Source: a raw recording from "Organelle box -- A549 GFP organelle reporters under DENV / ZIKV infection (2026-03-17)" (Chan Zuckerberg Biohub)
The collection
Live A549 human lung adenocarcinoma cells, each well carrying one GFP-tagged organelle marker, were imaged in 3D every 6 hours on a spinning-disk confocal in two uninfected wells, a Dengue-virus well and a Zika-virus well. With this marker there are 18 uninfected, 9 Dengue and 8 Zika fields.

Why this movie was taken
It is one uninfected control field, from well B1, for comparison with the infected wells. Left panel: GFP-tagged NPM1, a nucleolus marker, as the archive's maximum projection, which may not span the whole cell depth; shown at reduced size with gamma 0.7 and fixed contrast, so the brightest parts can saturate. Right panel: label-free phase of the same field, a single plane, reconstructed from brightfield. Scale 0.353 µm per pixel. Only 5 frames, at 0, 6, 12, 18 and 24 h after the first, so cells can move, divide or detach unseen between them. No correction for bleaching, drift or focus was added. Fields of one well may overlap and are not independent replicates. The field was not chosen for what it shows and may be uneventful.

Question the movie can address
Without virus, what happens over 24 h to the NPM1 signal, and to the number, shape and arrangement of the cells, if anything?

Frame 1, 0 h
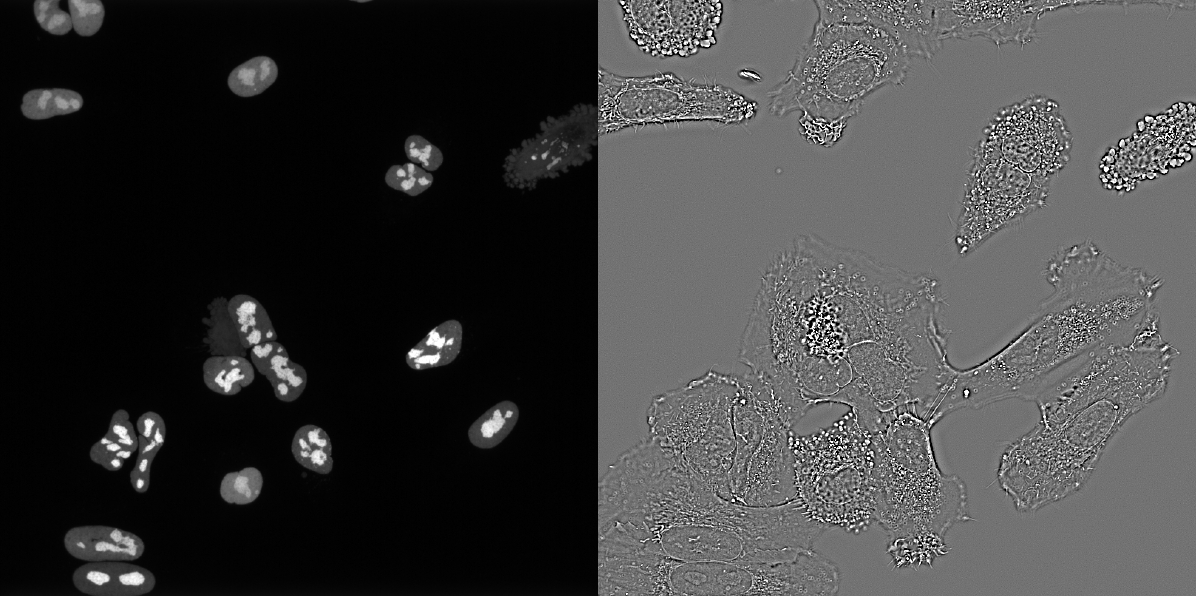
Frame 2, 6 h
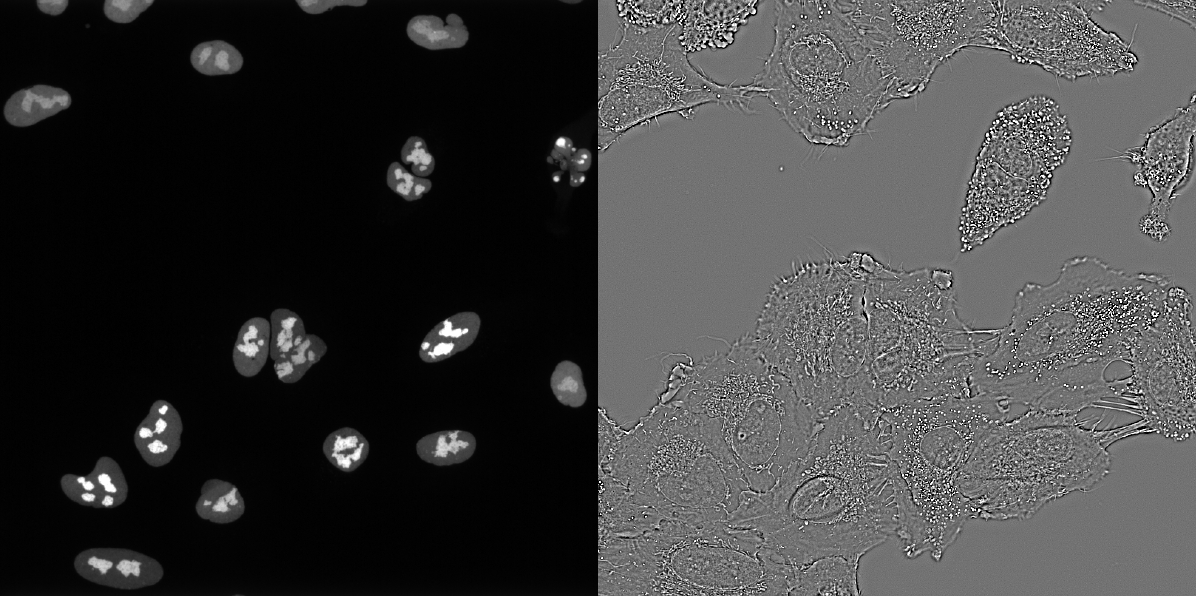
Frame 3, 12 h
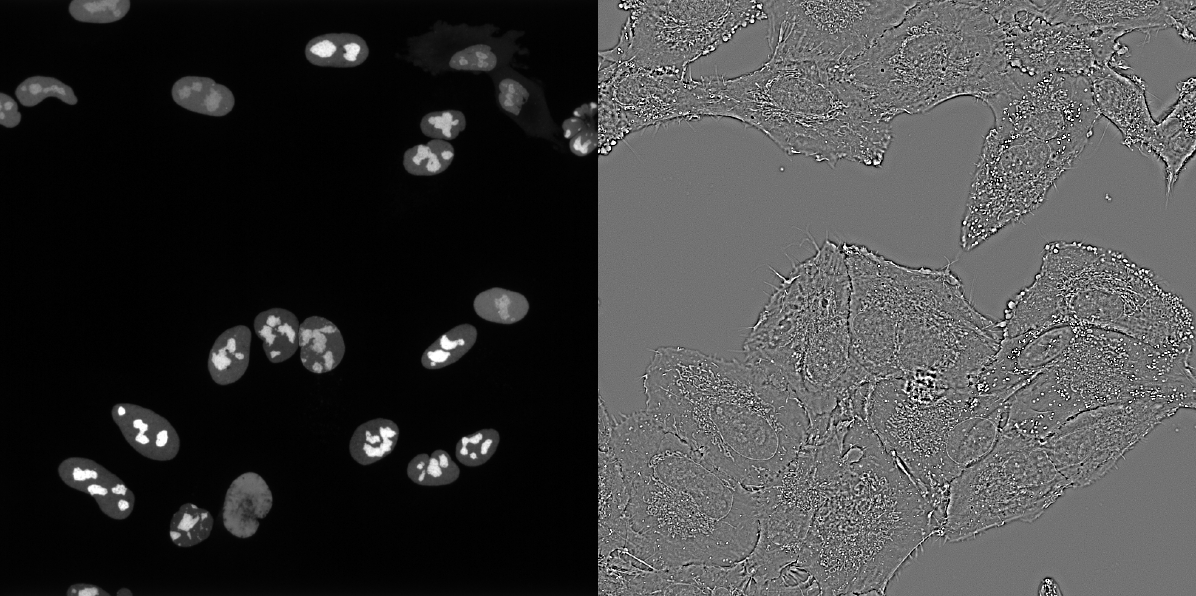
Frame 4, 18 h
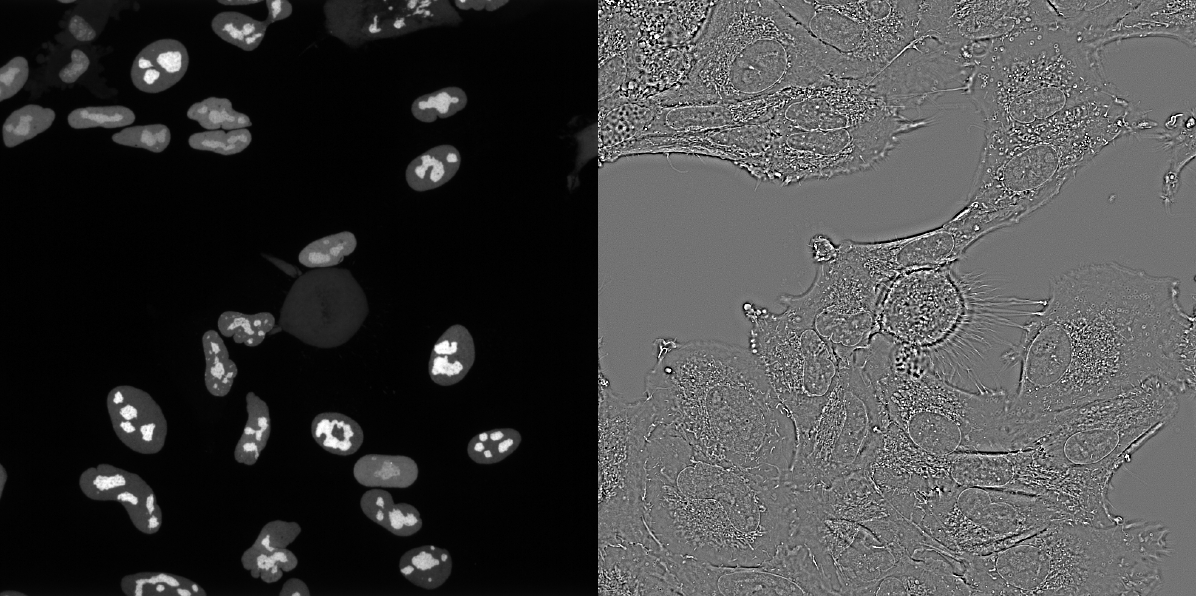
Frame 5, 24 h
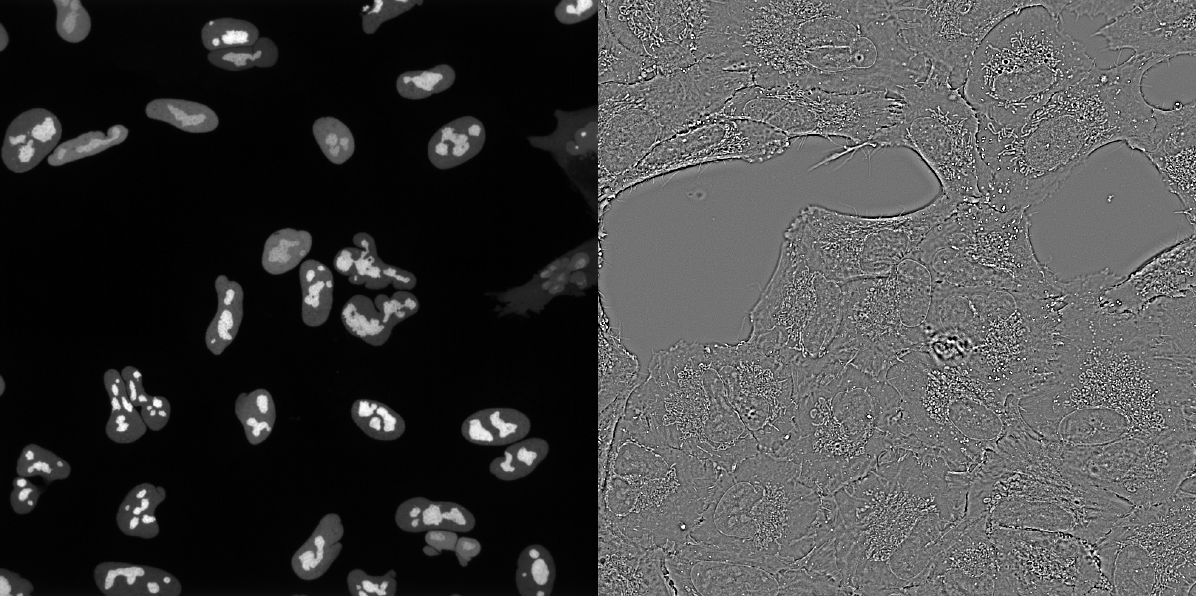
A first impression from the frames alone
Two NPM1 partition states: weak nuclei have dimmer nucleoli and also a brighter nucleoplasm. Seen: a minority of nuclei carry dim nucleoli in a nucleoplasm brighter than that of their strong-contrast neighbours, in every frame and often next to strong nuclei on the same substrate. Established: NPM1 is held in nucleoli by binding rRNA and arginine-rich proteins, so distribution depends on binding partners and on the protein itself. Inference: simply lowering the reporter level should dim both compartments, so the opposite shifts suggest a different partition. Candidates are fewer nucleolar binding sites (low Pol I output), a tagged product that binds poorly, or a different ratio of tagged to untagged NPM1. Grouping at the upper left fits a clone. If unrecognised, this mixture would confound any infected-versus-control comparison of nucleolar NPM1.

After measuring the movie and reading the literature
Two distinct classes of NPM1 nuclei in controls
In uninfected lung cancer cells carrying a glowing nucleolus marker, 33 of 115 measured nuclei held the marker only about 1.9 times as concentrated in nucleoli as around them, against about 5 times in the other 82, with none between 2.25 and 3.5; the cause is untested, but a mixed cell population is the likeliest reason.

The cause of this finding is untested: there is no genotype, blot, second nucleolar marker or dense lineage, and the record does not say how the line was made. What follows separates what is seen from what is inferred.

NPM1 normally concentrates in the outer nucleolus, held by ribosomal RNA and arginine-rich partners. The first reader saw nuclei with dimmer nucleoli and a brighter nucleoplasm. Measurement confirms it. After undoing the display gamma, 33 of 115 nucleus-frames have a nucleolus-to-nucleoplasm ratio near 1.9 and 82 near 5.1, with none between 2.25 and 3.5. A percentile measure needing no nucleolar outline shows the same gap.

Ordinary explanations are weak. The split holds at matched area and matched brightness. In dim strong-class nuclei both compartments fall together, keeping a ratio of 4.4, so less reporter does not make a weak nucleus. Weak nuclei are 4-5% softer at their edges, too little to explain a 2.5-fold change. Projection tends to blur the difference instead of creating it, though raw stacks were not available. Weak nuclei still have visible nucleoli in phase.

All 5 other movies opened show both classes, the weak one at 9-37% of nucleus-frames; ZIKV_1 is least clean, with 20 of 168 in the gap. 

Are the classes lasting? Close mutual pairs, sister-like but unproven, agree in 16/16, 19/21 and 24/26 cases. Strict position links across 6 h keep class in 48 of 51, and weak stays weak in 11 of 13. Loose links are poorer: 25 of 37 weak starts stay weak. Viewed exceptions mostly look like different cells or prophase, but some, including one in the main movie, are unresolved. Wider patches are significant in only 2 of 6 movies.

The likeliest reading (about 55%) is a mixed population in which some cells carry a poorly retained tagged NPM1. Nearest precedent: NPM1 lacking its RNA-binding or oligomerisation domain is poorly retained in nucleoli (PMC4786410); the R2 isoform is nucleoplasmic (PMC5707013). Against a pure tag defect, weak nuclei are also smaller, slightly fainter and rougher in phase. That fits a distinct subclone, but also the main rival (about 27%), a genuine state such as stress or phosphorylation, known to release NPM1.

Practical value: in the 4 uninfected fields measured, the class mix varied fourfold. An infected-versus-control comparison of mean nucleolar NPM1 in this dataset should therefore classify nuclei first. No paper found reports this mixture in such a line.

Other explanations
1. Physiological cell state (low rRNA output, redox or phosphorylation-driven release), about 0.27. For: known NPM1 release under stress (PMC5133708; PMC13663732); rougher phase texture, smaller and slightly fainter nuclei. Against: near-empty gap, no rise over time, largest-nucleolus solidity 0.83 in both (coarse test).
2. Switching within one interphase, about 0.13 (may overlap with 1). Loose links (under 40 px): 138 of 156 same class v 104 expected, but 12 weak-to-strong and 6 strong-to-weak. Strict links (under 22 px, area within 30%): 48 of 51 same; weak stays weak in 11 of 13. Strict exceptions: uninfected1_4 f2-3 at (89,506) and f3-4 at (185,11), DENV_0 f4-5 at (381,439). I viewed 8 candidate sites, including the first and third of these; most pair nuclei that look different, two look like prophase, but identity across 6 h is not proven. The main-movie pair (241,486) f1, 1.94, to (220,502) f2, 4.04, is unresolved. Concordance is inflated by like neighbours and depressed by mis-links.
3. Mitotic exit or prophase as the whole weak class, under 0.03: 4 of 123 weak nuclei have a cytoplasmic halo; a few mottled members (main f3, (246,504)) are probably prophase.
4. Projection, focus, saturation or gamma, about 0.02: saturation lowers strong ratios and out-of-focus nucleolar light raises strong nucleoplasm, both against the finding. The maximum projection may change ratio values and was not checked in 3D.

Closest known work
Nearest: PMC4786410 (opened, passages). NPM1 constructs lacking the RNA-binding or oligomerisation domain fail to accumulate normally in nucleoli. Same: weaker nucleolar retention when binding is impaired. Differs: deliberate mutants. Left as new: an unprompted two-class mixture within one uninfected A549 reporter line.
PMC5707013 (opened): eGFP-NPM1 wild type nucleolar, R2 isoform nucleoplasmic in HEK293; transfected isoforms.
PMC5838202 (opened): distinct nucleolar and nucleoplasmic NPM1 oligomers, co-oligomerising isoforms; not classes of cells.
PMC5133708 (opened) and PMC13663732 (opened): stress or phosphorylation moves NPM1 to nucleoplasm; treatment-driven.
PMC11037917 (opened): says random integration of the large split-mNeonGreen fragment gives heterogeneous expression; level, not partition.
Abstract only: PMC6265330, PMC5827731, PMC11098740.

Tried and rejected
Reporter level alone: rejected by brightness matching and by dim strong nuclei. Area, saturation, threshold choice: rejected. Focus: a 4-5% difference exists but is too small. A third gene-dose class: pooled uninfected 2D mixture prefers two (BIC 734 v 746), main and ZIKV_1 ratios slightly prefer three; not claimed. Infection effect on class share: not tested (one field each). Loose tracking as proof of stability: rejected, since 12 of 37 weak starts end strong; strict tracking gives 2 of 13 but is small. Wide clone-like patches as a general feature: rejected, 2 of 6 movies only. Claim that weak and strong nuclei look the same without label: withdrawn, texture differs. A check stopped on a formatting error and was rerun as a check.

